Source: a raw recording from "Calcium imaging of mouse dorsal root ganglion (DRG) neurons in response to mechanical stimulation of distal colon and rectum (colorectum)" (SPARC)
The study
The authors image dorsal root ganglia (DRG) from T12 to S1, kept alive ex vivo (32–34°C Krebs solution) and still connected to the mouse colorectum. They apply mechanical stimuli (distension, mucosal shear) and then chemical stimuli to the colorectum, to characterise its sensory neurons and where they lie in the ganglia.

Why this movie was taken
It is one of many recordings collected to survey responses ganglion by ganglion, not selected for what it shows, so it may be uneventful. It shows an L1 ganglion of a 9.4-week male (saline group). The stimulus, read from the file name, is probably graded colorectal distension (15 to 60 mmHg); onset times are not recorded. VGLUT2 sensory neurons express GCaMP6f (brighter when calcium rises); only a small share of a ganglion's neurons serve the colon. Widefield. Top: fluorescence as deposited, reduced in size. Bottom: same field, aligned, each spot's rise over baseline relative to its surroundings (black none, white 4%), lightly smoothed; it hides field-wide changes, and movement, focus shifts or debris can light it up; rings or crescents are probably dust. 175 frames, 0 to 34.8 s, one kept in 20, so brief events can be missed. Scale not recorded.

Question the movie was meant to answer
Do any cells in this ganglion change their calcium signal during the recording, and if so, where and when?

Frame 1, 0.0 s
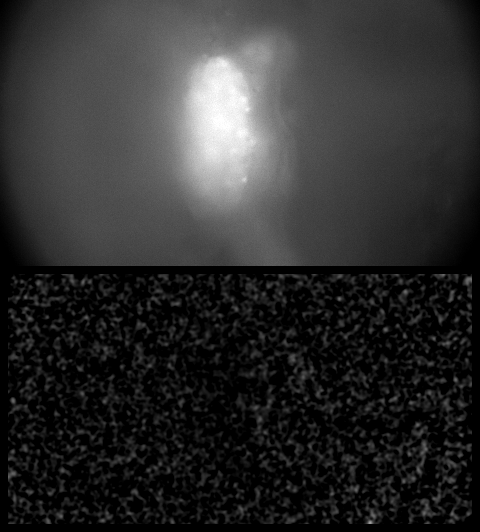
The L1 dorsal root ganglion holds the cell bodies of sensory neurons, and its VGLUT2 neurons, which include most nociceptors and many mechanoreceptors, fill the bright oval with resting GCaMP6f fluorescence. Each neuron sends one branch to the periphery and one to the spinal cord; the fainter tissue at the two ends of the oval is probably root or nerve. The few that serve the colon reach it through the splanchnic nerves. When the wall stretches, mechanically gated channels in their endings depolarise the membrane, and spikes travel toward the cord. As spikes invade the soma, voltage-gated calcium channels open and GCaMP6f brightens. In a similar preparation, single spikes gave separate transients up to about 4 Hz and merged by 8 Hz (PMC6513768), so one spike's signal falls within a few hundred milliseconds, while a train keeps it raised. Graded distension, probably the stimulus here, should therefore pick out scattered somata, with high-threshold cells joining only at higher pressure.

At this moment the ganglion appears at rest. The rise map shows mostly fine speckle, somewhat weaker over the ganglion than outside it, and no soma-sized spot stands out. A few small bright points along one flank of the ganglion are probably superficial or strongly expressing neurons; brightness in a single frame reflects indicator amount and depth as much as calcium, so it does not show that they are firing.

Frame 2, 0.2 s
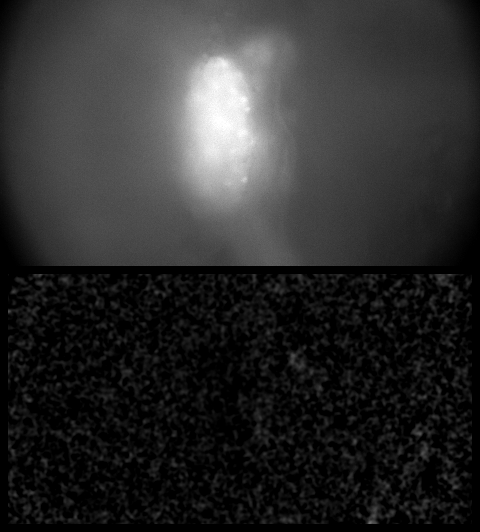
The ganglion's neurons remain at rest: over this fifth of a second no compact, soma-sized spot rises out of the speckle. A diffuse, faint glow lies along the flank with the small bright cells in both frames. It is wider than one cell and no cell within it brightens on its own, so uneven resting light is a better reading than firing. A strong burst could have lifted a soma's calcium within this interval, so either the colon's afferents are not yet being driven or any firing is too weak or too deep to show. The rise map is darkest over the ganglion itself, probably because its strong resting fluorescence makes photon noise relatively smaller. A superficial responding soma should therefore stand out well there, although light from the many resting cells around it would dilute its change.

The faint patch beside the ganglion was already hinted at in the first frame and lies outside the packed cell bodies, near the thin tissue edge alongside it. Slight movement of that tissue is more likely than neuronal calcium.

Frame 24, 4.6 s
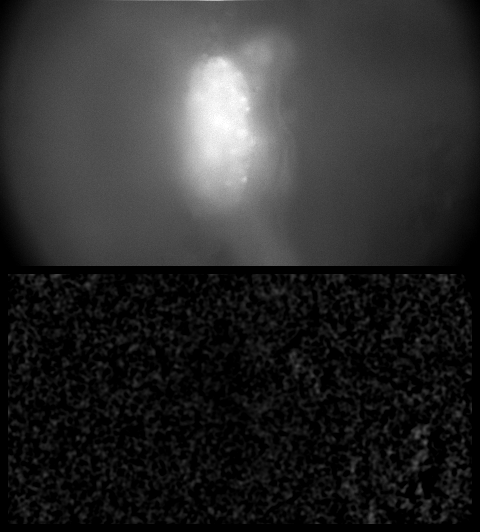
The ganglion's neurons stay quiet over these four seconds. No compact soma-sized spot rises and persists among the packed cell bodies. The diffuse glow along the flank with the bright cells weakens unevenly, and a faint spot at the ganglion's margin near 2.2 s is no stronger than noise at that dim border; neither looks like a firing cell. Strong sustained firing in a superficial neuron should have shown here. It may be uncommon in this ganglion, though: the splanchnic nerves that feed L1 carry few muscular stretch afferents, which adapt faster to maintained distension than pelvic ones, and many high-threshold endings that need noxious pressure (PMC6288476). Either the colon has not yet been stretched, the pressure is below threshold, or the responding cells are too few, deep or dim to detect.

The faint patch beside the ganglion comes and goes, and at 3.2 s it stretches into a streak along the thin tissue edge. A firing soma would brighten as a compact spot in one place, so this supports the earlier reading of slight tissue movement. The flickering patches farther out lie well away from the ganglion and are probably also movement.

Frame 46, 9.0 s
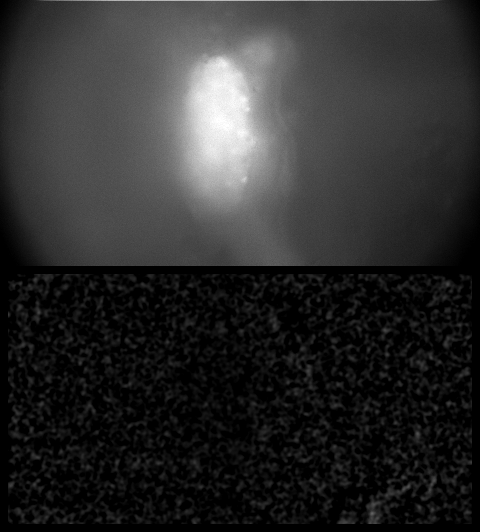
The ganglion's neurons remain quiet through 9.0 s. No soma-sized rise appears among the packed cell bodies or the bright cells along the flank, so there is still no sign of colonic afferents being recruited. Calcium from a short burst could rise and largely decay between the kept frames, but sustained firing in a superficial soma should have spanned several of them. This silence therefore argues mainly against strong, maintained drive. It cannot separate an unstretched colon from a ganglion with few or deep colonic neurons.

The tissue itself is being moved slightly. The ganglion leans toward the neighbouring edge between about 6 and 8.8 s, by a few hundredths of a soma's width, then eases back. Over the same period the edge lights up as a streak at 6.8 s, shortens, and has almost gone by 9.0 s. A membrane or fibre shifting with the preparation explains this; calcium in axons there cannot be excluded but is less likely. The patches far from the ganglion flicker in the same few places, as attached tissue moving slightly would.

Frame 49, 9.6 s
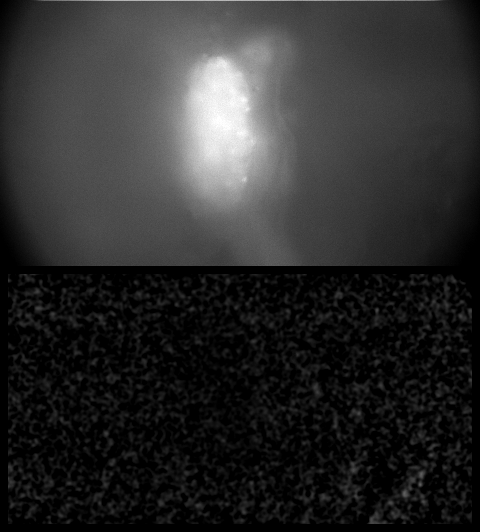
The ganglion's neurons stay at rest over these 0.6 s. No soma-sized rise stands out among the packed cell bodies or the bright cells along the flank, so there is still no sign of colonic afferents firing. So short a quiet stretch adds little to the earlier silence, and a few weakly driven or deep neurons could still be missed.

What changes lies outside the ganglion. The thin tissue edge beside it faintly lights up again from 9.2 s, along the same line as before, which again fits slight movement better than calcium. Far from the cell bodies, two diffuse bands strengthen by 9.4 s on either side of a darker gap. A rise paired with a dark gap is what a fold of tissue or loose material would give as it shifts across the background, probably moved by bath flow; a firing neuron would brighten as one compact, stationary spot.

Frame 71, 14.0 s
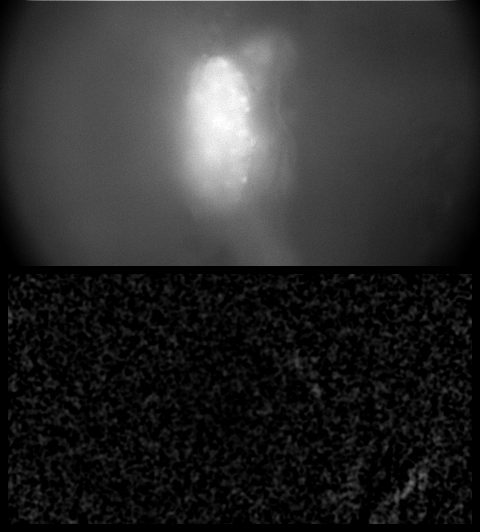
The ganglion's neurons show no clear calcium response through 14.0 s: no soma-sized rise stands out and holds its place among the packed cell bodies, and the bright cells along the flank keep their resting GCaMP6f signal. Sustained firing in a superficial colonic afferent should have spanned several of these frames, so strong, maintained drive remains unlikely. Brief bursts, or weak firing in deep cells, could still be missed.

The tissue edge beside the ganglion now stays faintly lit, but the strongest part shifts back and forth along it. The part nearer the ganglion stands out at 11.8 and 12.6 s, and two separate patches are present by 13.2 s. With no steady order of spread, a membrane or fibre flexing slightly explains this better than activity travelling along axons.

Far from the cell bodies, the paired bands keep their position for over four seconds while their strength flickers. Material that holds its place like this is probably an attached fold that has shifted slightly.

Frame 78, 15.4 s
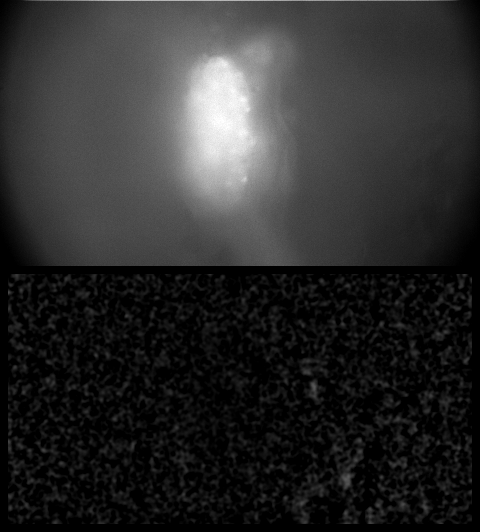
One small area among the packed cell bodies, near the flank with the bright cells, may be starting to brighten. A faint soma-sized spot can be made out at 15.0 and 15.2 s and is weaker at 15.4 s, rising by only a few tenths of a percent over its surroundings. That is close to noise, so it is at most a possible neuron beginning to fire. The bright cells along the flank keep their resting GCaMP6f signal, and nothing else among the cell bodies suggests that colonic afferents are being recruited.

Beside the ganglion, the signal near the tissue edge narrows from two patches to one compact spot, clearest at 15.2 s, while the patch nearer the ganglion fades and a faint band forms. The spot is more soma-like than the earlier streaks, but it lies outside the packed cell bodies and was already part of the shifting pattern, so slight movement remains likelier than a firing cell.

Far from the cell bodies, the outer band fades and the inner one strengthens between 15.0 and 15.2 s. The tissue-edge pattern changes at about the same time, so one small shared movement of the preparation probably underlies both.

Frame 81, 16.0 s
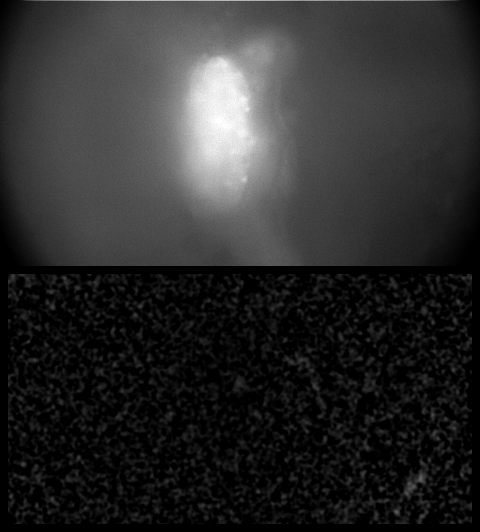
The faint spot among the packed cell bodies, near the flank with the bright cells, continues to rise and is now the first candidate for a responding neuron. It peaks near 15.8 s, about 0.5% above its surroundings, and is still there at 16.0 s, in the same place and roughly the size of a soma. Averaged over a second it stands above the noise elsewhere in the ganglion. It has built over a second or more rather than jumping up, so a single burst of spikes fits poorly; slowly increasing firing, possibly in a deeper or dimmer cell, would fit better.

Movement is a serious alternative. By 15.6 s the ganglion has shifted slightly toward the neighbouring edge, a dark patch lies just outside the same flank, and a bright streak with a dark partner appears near the tissue at one end. The streak and dark patch weaken by 15.8 s while the spot remains, and the spot began before this shift, which slightly favours calcium. The whole field also dims briefly at 15.6 s, but a change shared by every cell cannot produce one local spot.

The compact spot at the neighbouring tissue edge gives way to a thin streak, again fitting movement. Far away, the bands disappear by 15.8 s and a patch lights up farther out by 16.0 s, as tissue shifting with the ganglion would give.

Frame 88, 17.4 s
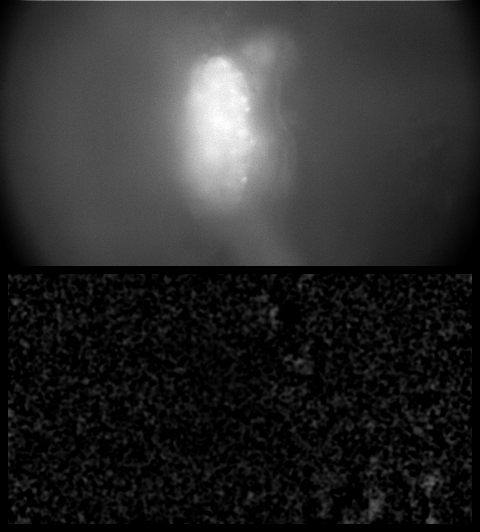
The candidate neuron near the ganglion's flank loses its signal abruptly. Its spot is still clear at 16.2 and 16.4 s, then is barely above the speckle at 16.6 s and lost by 16.8 s. A rise that builds over a second or more and vanishes in a fraction of a second is the reverse of a burst, which lifts soma calcium quickly and lets it fall more slowly. Firing that ramps up and then stops could do it, because one spike's signal fades within a few hundred milliseconds, so the cell remains unconfirmed. No other soma rises, so there is still no sign of broad colonic drive.

The tissue around the ganglion keeps shifting. The streak along the neighbouring edge strengthens until 16.4 s, then is gone by 16.8 s, leaving a small patch that persists. From 17.2 s the tissue at one end of the ganglion gains a bright patch beside a dark one, as an edge moving sideways would. The ganglion stays displaced toward that edge to 17.4 s, well after the spot has gone, so displacement alone does not explain the spot. Far away, the outlying patch persists and another joins it, probably loosely held material.

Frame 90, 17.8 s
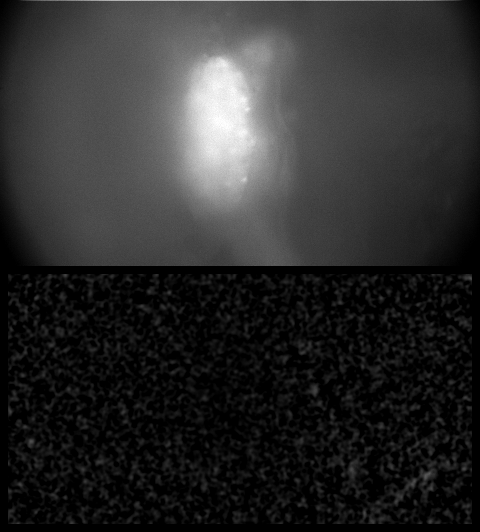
The ganglion's neurons stay at rest over these 0.4 s: no soma-sized rise appears among the packed cell bodies, and the candidate near the flank does not return. A single faint, short rise with no repeat remains unconfirmed, and gives no sign of a colonic afferent under maintained drive.

The surrounding tissue settles instead. The paired bright and dark patches at one end of the ganglion are both gone by 17.6 s, and the patch at the neighbouring tissue edge weakens sharply at the same time. Soma calcium usually takes longer than 0.2 s to clear after strong firing, and a dark partner vanishing in step is better explained by tissue slipping back to its earlier position. A small spot farther along that edge at 17.8 s appears in only one frame, so it cannot be read as activity. Far away, the two outlying patches give way to a faint oblique band, again fitting loose, moving material.

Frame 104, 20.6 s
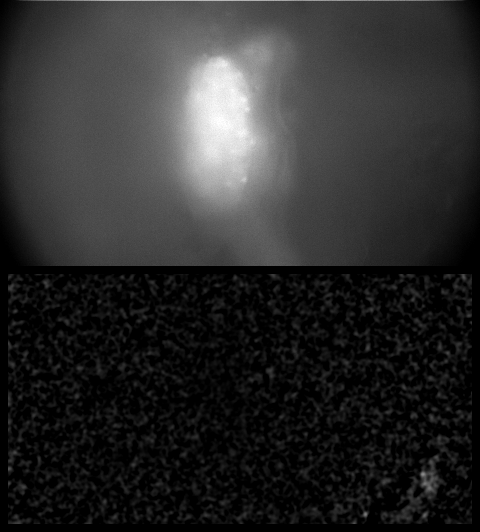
The ganglion's neurons stay at rest through 20.6 s: no soma-sized rise appears and holds among the packed cell bodies, and the candidate near the flank has not returned. The ganglion itself moves slightly away from the neighbouring edge between about 18.4 and 20 s and then holds its new place. The edge goes quiet: its small spot leaves at most a trace at 18.2 s and is lost by 18.8 s, too faint and brief to count as firing. Once the tissue settles, movement is less likely to hide or mimic a response, so this silence argues somewhat more firmly against sustained drive in superficial colonic afferents. Weak or deep firing could still be missed. A slow shift that is then held could be a gentle pull from the attached colon, but it is too small to be sure.

The only clear change in the rise map is far from the cell bodies. The oblique band nearly vanishes at 18.2 s, returns as a long streak by 18.8 s, then shortens into an irregular clump that roughly keeps its place from 19.6 s. Staying put for a second is compatible with calcium, but the changing outline and adjoining dark gap fit loosely held material shifting and settling better than a neuron.

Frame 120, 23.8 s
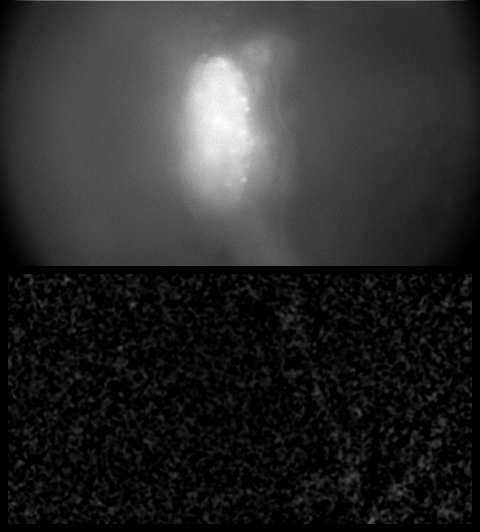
The ganglion's neurons stay at rest through 23.8 s: no soma-sized rise appears and holds among the packed cell bodies, the bright cells along the flank keep their resting GCaMP6f signal, and the candidate near that flank has not returned. Until 23.2 s the adjoining tissue is also nearly still, so a superficial afferent firing steadily should have been easy to see. Colonic drive reaching this ganglion therefore still looks absent, weak or confined to deep cells.

Far from the cell bodies, the clump holds its place and narrows to a more compact spot by 23.2 s, which is more soma-like than before. By 23.8 s it has broken up into faint, scattered patches, while a dim patch appears at the outer edge of the tissue at one end of the ganglion. Calcium could fall in 0.6 s, but that would not spread signal over a wide area, so a small shift of the preparation or loose material is likelier.

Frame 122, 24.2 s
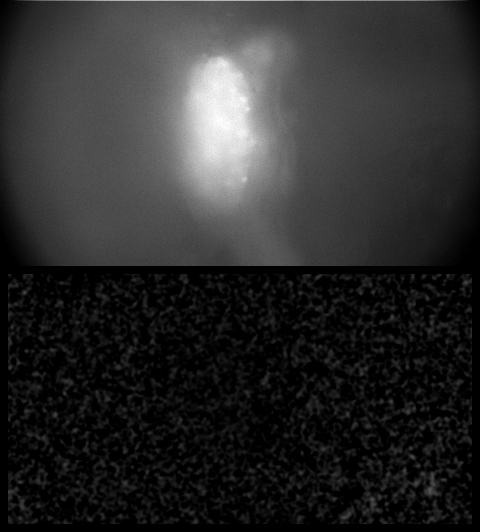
The ganglion's neurons stay at rest over these 0.4 s: no soma-sized rise appears among the packed cell bodies, and the candidate near the flank has not returned. So short a silence adds little to the case against sustained colonic drive.

What happens is mechanical. The ganglion steps back toward the neighbouring edge by 24.0 s, a few hundredths of a soma's width, ending about four seconds spent displaced the other way. An abrupt release after a steady hold is what a relaxing pull on the preparation would give. The surrounding changes fit this step: the dim patch at the tissue near one end is gone by 24.0 s, while a faint patch appears near the neighbouring tissue edge and has nearly faded by 24.2 s.

Far from the cell bodies, the faint patches line up at 24.0 s on either side of an oblique dark gap, then mostly fade by 24.2 s, leaving a small patch farther out. Bright material paired with a dark gap is what tissue moving with the ganglion would produce.

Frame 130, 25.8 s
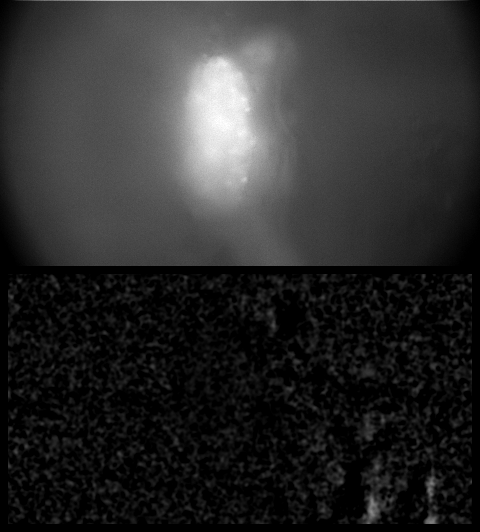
The ganglion's neurons show no calcium response through 25.8 s, even as the tissue around them starts to move again. No soma-sized rise appears and holds among the packed cell bodies, and the candidate near the flank has not returned.

The tissue at one end of the ganglion brightens on one side and darkens on the other: the dark side is faintly visible at 25.6 s and the pair is clear by 25.8 s. The same pairing appeared around 17.2 s, so this tissue has probably shifted sideways again. Bath flow could do this, as could a tug passed along from the attached colon, but with no stimulus times the pairing cannot be taken as a sign of distension.

Far from the cell bodies, the small outlying patch holds its place and lengthens into a streak, and a second streak beside a dark gap strengthens from 25.6 s. Holding for over a second is compatible with calcium, but the elongated shapes and the dark gap fit shifting material better than somata.

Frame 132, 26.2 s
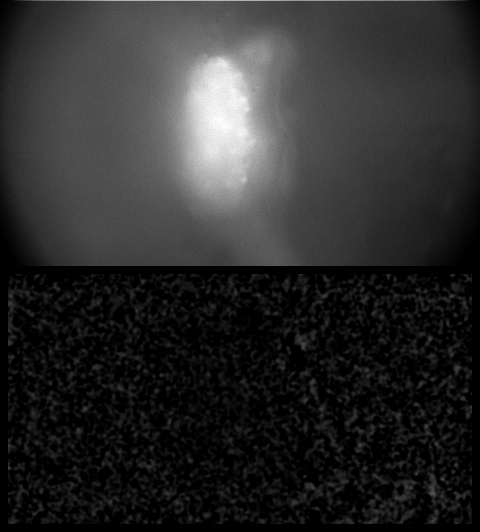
The ganglion's neurons stay at rest over these 0.4 s: no soma-sized rise appears among the packed cell bodies, and the candidate near the flank has not returned. This bout of tissue movement therefore comes with no visible recruitment of colonic afferents, though weak or deep firing could be missed.

The ganglion is pulled abruptly away from the neighbouring edge. Between 25.8 and 26.0 s it jumps by about a twentieth of a soma's width, past its earlier position, and stays there at 26.2 s. The bright side of the pair at the ganglion's end weakens by 26.0 s while the dark side lingers, and both are lost by 26.2 s; a small patch with a dark gap beside it takes over at the neighbouring tissue edge. One displacement of the whole preparation would change the contrast at both places together; a firing cell would not need a dark partner.

Far from the cell bodies, both streaks persist at 26.0 s, then collapse together to faint traces by 26.2 s. Such a joint, abrupt loss fits shifting material better than calcium clearing independently in separate cells.

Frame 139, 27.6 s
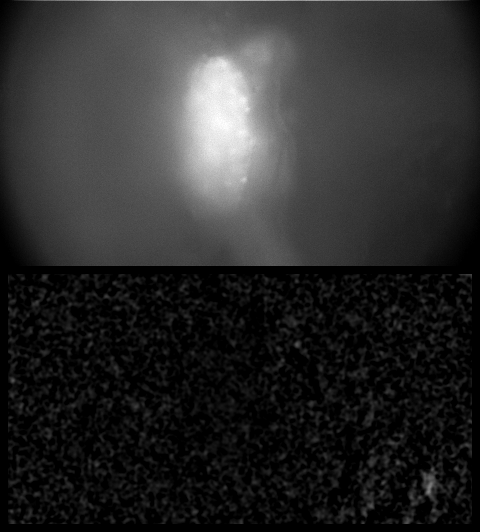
The ganglion's neurons stay at rest through 27.6 s while the ganglion is held displaced: no soma-sized rise appears and holds among the packed cell bodies, and the candidate near the flank has not returned. The abrupt shift has therefore been followed by more than a second without visible colonic recruitment, although weak or deep firing could be missed.

The ganglion continues to creep away from the neighbouring edge rather than easing back. The bright patch there fades by 26.8 s, but light stays reduced beside it, and by 27.6 s a thin dark band runs along the line where the edge lay before. A small compact spot stands out at its end at 27.4 and 27.6 s. It is rounder than the streaks, but it is faint, outside the packed cell bodies and next to a strip losing light, so a displaced membrane is likelier than a firing cell.

Far from the cell bodies, a patch flickers from 26.4 s, then strengthens and holds from 27.2 s. Staying in place would suit sustained calcium, but its irregular, drawn-out outline and the weaker streaks around it again favour loosely held material.

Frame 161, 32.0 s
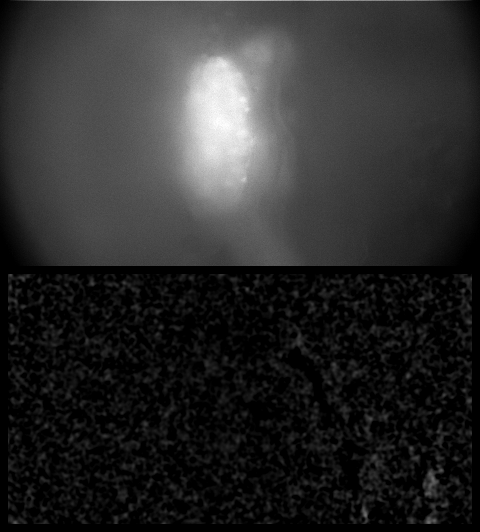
The ganglion's neurons stay at rest through 32.0 s: no soma-sized rise appears and holds among the packed cell bodies, the bright cells along the flank keep their resting GCaMP6f signal, and the candidate near that flank has not returned. All this time the ganglion stays pulled away from the neighbouring edge, on a plateau from about 28 s. The hold has now lasted six seconds, close to the five-second distension steps used in similar recordings (PMC6513768), so the colon may be stretched during it. That is a guess, but it makes the silence more telling against sustained firing in superficial colonic afferents, though not against weak or deep firing.

The small spot at the neighbouring tissue edge proves not to be a lone cell. It comes and goes, visible at 29.0 and 30.6 s but lost at 29.8 and 31.2 s, and at 28.4, 29.0 and most clearly 32.0 s a dark curved band runs away from it. A long band losing light beside a small gain is what a shifted membrane or fibre would give, so movement is now better supported.

Far from the cell bodies, the patch keeps its place for over four seconds, changing outline and dimming by 32.0 s. That persistence suggests material resting or attached there rather than drifting freely; its irregular shape still does not suit a soma.

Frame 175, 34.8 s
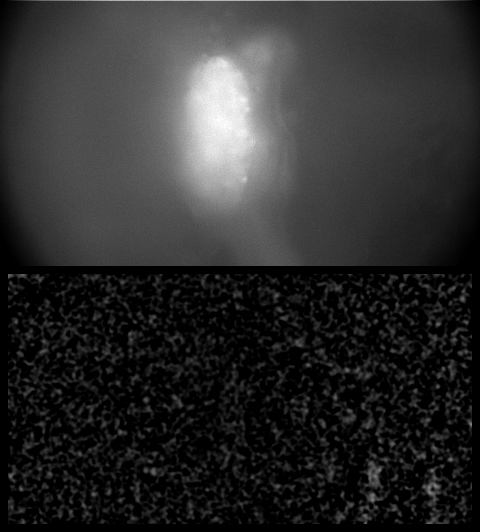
The ganglion's neurons stay at rest to the end of the recording. No soma-sized rise holds among the packed cell bodies, and the candidate near the flank does not return. Just after 32.0 s the ganglion is released: by 32.8 s it is back near its starting place, again without any soma brightening. The speckle strengthens across the whole map at 34.8 s, inside and outside the ganglion, as it did in the first frame, so this is noise at the ends of the recording rather than shared activity.

The dark band from the neighbouring tissue edge shortens at 32.4 s, during the release, then by 34.4 s runs obliquely almost to the distant patches before largely vanishing. A thin membrane or strand joining the two places would explain why they have often changed together. The distant patch is lost at 32.4 s, returns by 33.0 s, lengthens into a streak and breaks up by 34.8 s, again unlike a soma.

Over 34.8 s, then, no neuron shows a confirmed calcium response; the faint rise that built up to 15.8 s and was lost after 16.4 s is the only candidate. The held displacements grew, from barely visible early on to clear at 19–24 s and largest at 26–32 s, which suggests rising distension tugging on the preparation. If so, the afferents in view stayed silent under it, but this cannot show that the ganglion lacks colonic afferents.

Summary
The L1 ganglion packs the somata of sensory neurons, a few of which carry stretch signals from the colon toward the cord. Stretch opens mechanically gated channels in their endings; when the resulting spikes invade a soma, calcium enters through voltage-gated channels and GCaMP6f brightens. Graded distension, if applied here, should therefore light up scattered somata.

Instead, no VGLUT2 neuron showed a confirmed response in 34.8 s. One soma-sized spot near the flank with the bright cells built up from about 14–15 s, peaked near 15.8 s at about 0.5% above its surroundings, and vanished between 16.4 and 16.8 s.

The clear changes were mechanical. The ganglion was displaced by a few hundredths of a soma's width, held and released: at about 19–24 s, then more strongly at 26–32 s. The neighbouring tissue edge flickered, notably at 3.2, 6.8 and 11.8–16.4 s. Tissue at one end formed bright–dark pairs at 15.6, 17.2–17.4 and 25.8 s, mostly as the ganglion shifted. Distant patches changed shape in the same few places. Movement explains these better than firing.

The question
The movie answers partly. I saw no confirmed calcium response in any cell. The only candidate is the spot near the ganglion's flank, visible at about 15.0–16.4 s. It was the strongest local rise in the ganglion when averaged over a second, but its slow build and abrupt loss do not fit a burst, it partly overlapped tissue movement, and it did not repeat. The map at 9.6, 17.8 and 25.8 s shows no soma-sized rise among the packed cell bodies, while signals change outside them.

Test events added to the recording show the limit. Local rises of about 1.5% fading over two seconds or more would almost always be found, while 1% rises would often be missed. In a shear recording of this L1 ganglion, the same measure found a spot of 2–3%. Strong, sustained firing in superficial neurons is therefore unlikely; brief bursts between kept frames and deep or weak responses remain possible. The ganglion's total fluorescence only fell, by about 3%, as bleaching would give, so no large shared rise was hidden by the map.

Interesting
1. The ganglion may have been silent under distension. The splanchnic nerves serving L1 carry few muscular stretch afferents, and their many high-threshold endings need noxious pressure, above about 40 mmHg for serosal ones (PMC6288476). So responders may be few, deep or outside the focal plane. Confidence is moderate for superficial cells and low for deep ones. Analyse every frame at several depths, then stimulate the nerve or add high potassium to show that the cells can respond.

2. The displacements probably report the stimulus. The steps recur 8–9 s apart and the holds grow, and a second distension recording from an L1 ganglion of this mouse shows nearly the same sequence 0.8 s later. Two shear recordings do not, but neither does a third distension recording, so confidence is moderate. Bath flow is then a less likely cause. Record pressure with the images, and repeat with the colon disconnected or relaxed with nifedipine.

3. Small bright cells along one flank showed no transient. They could be superficial neurons with more indicator, neurons with high resting calcium, or autofluorescent cells. Confidence is low. Excite near 405–410 nm, where GCaMP depends little on calcium, image an indicator-free ganglion, and stain for GFP with neuronal and macrophage markers.

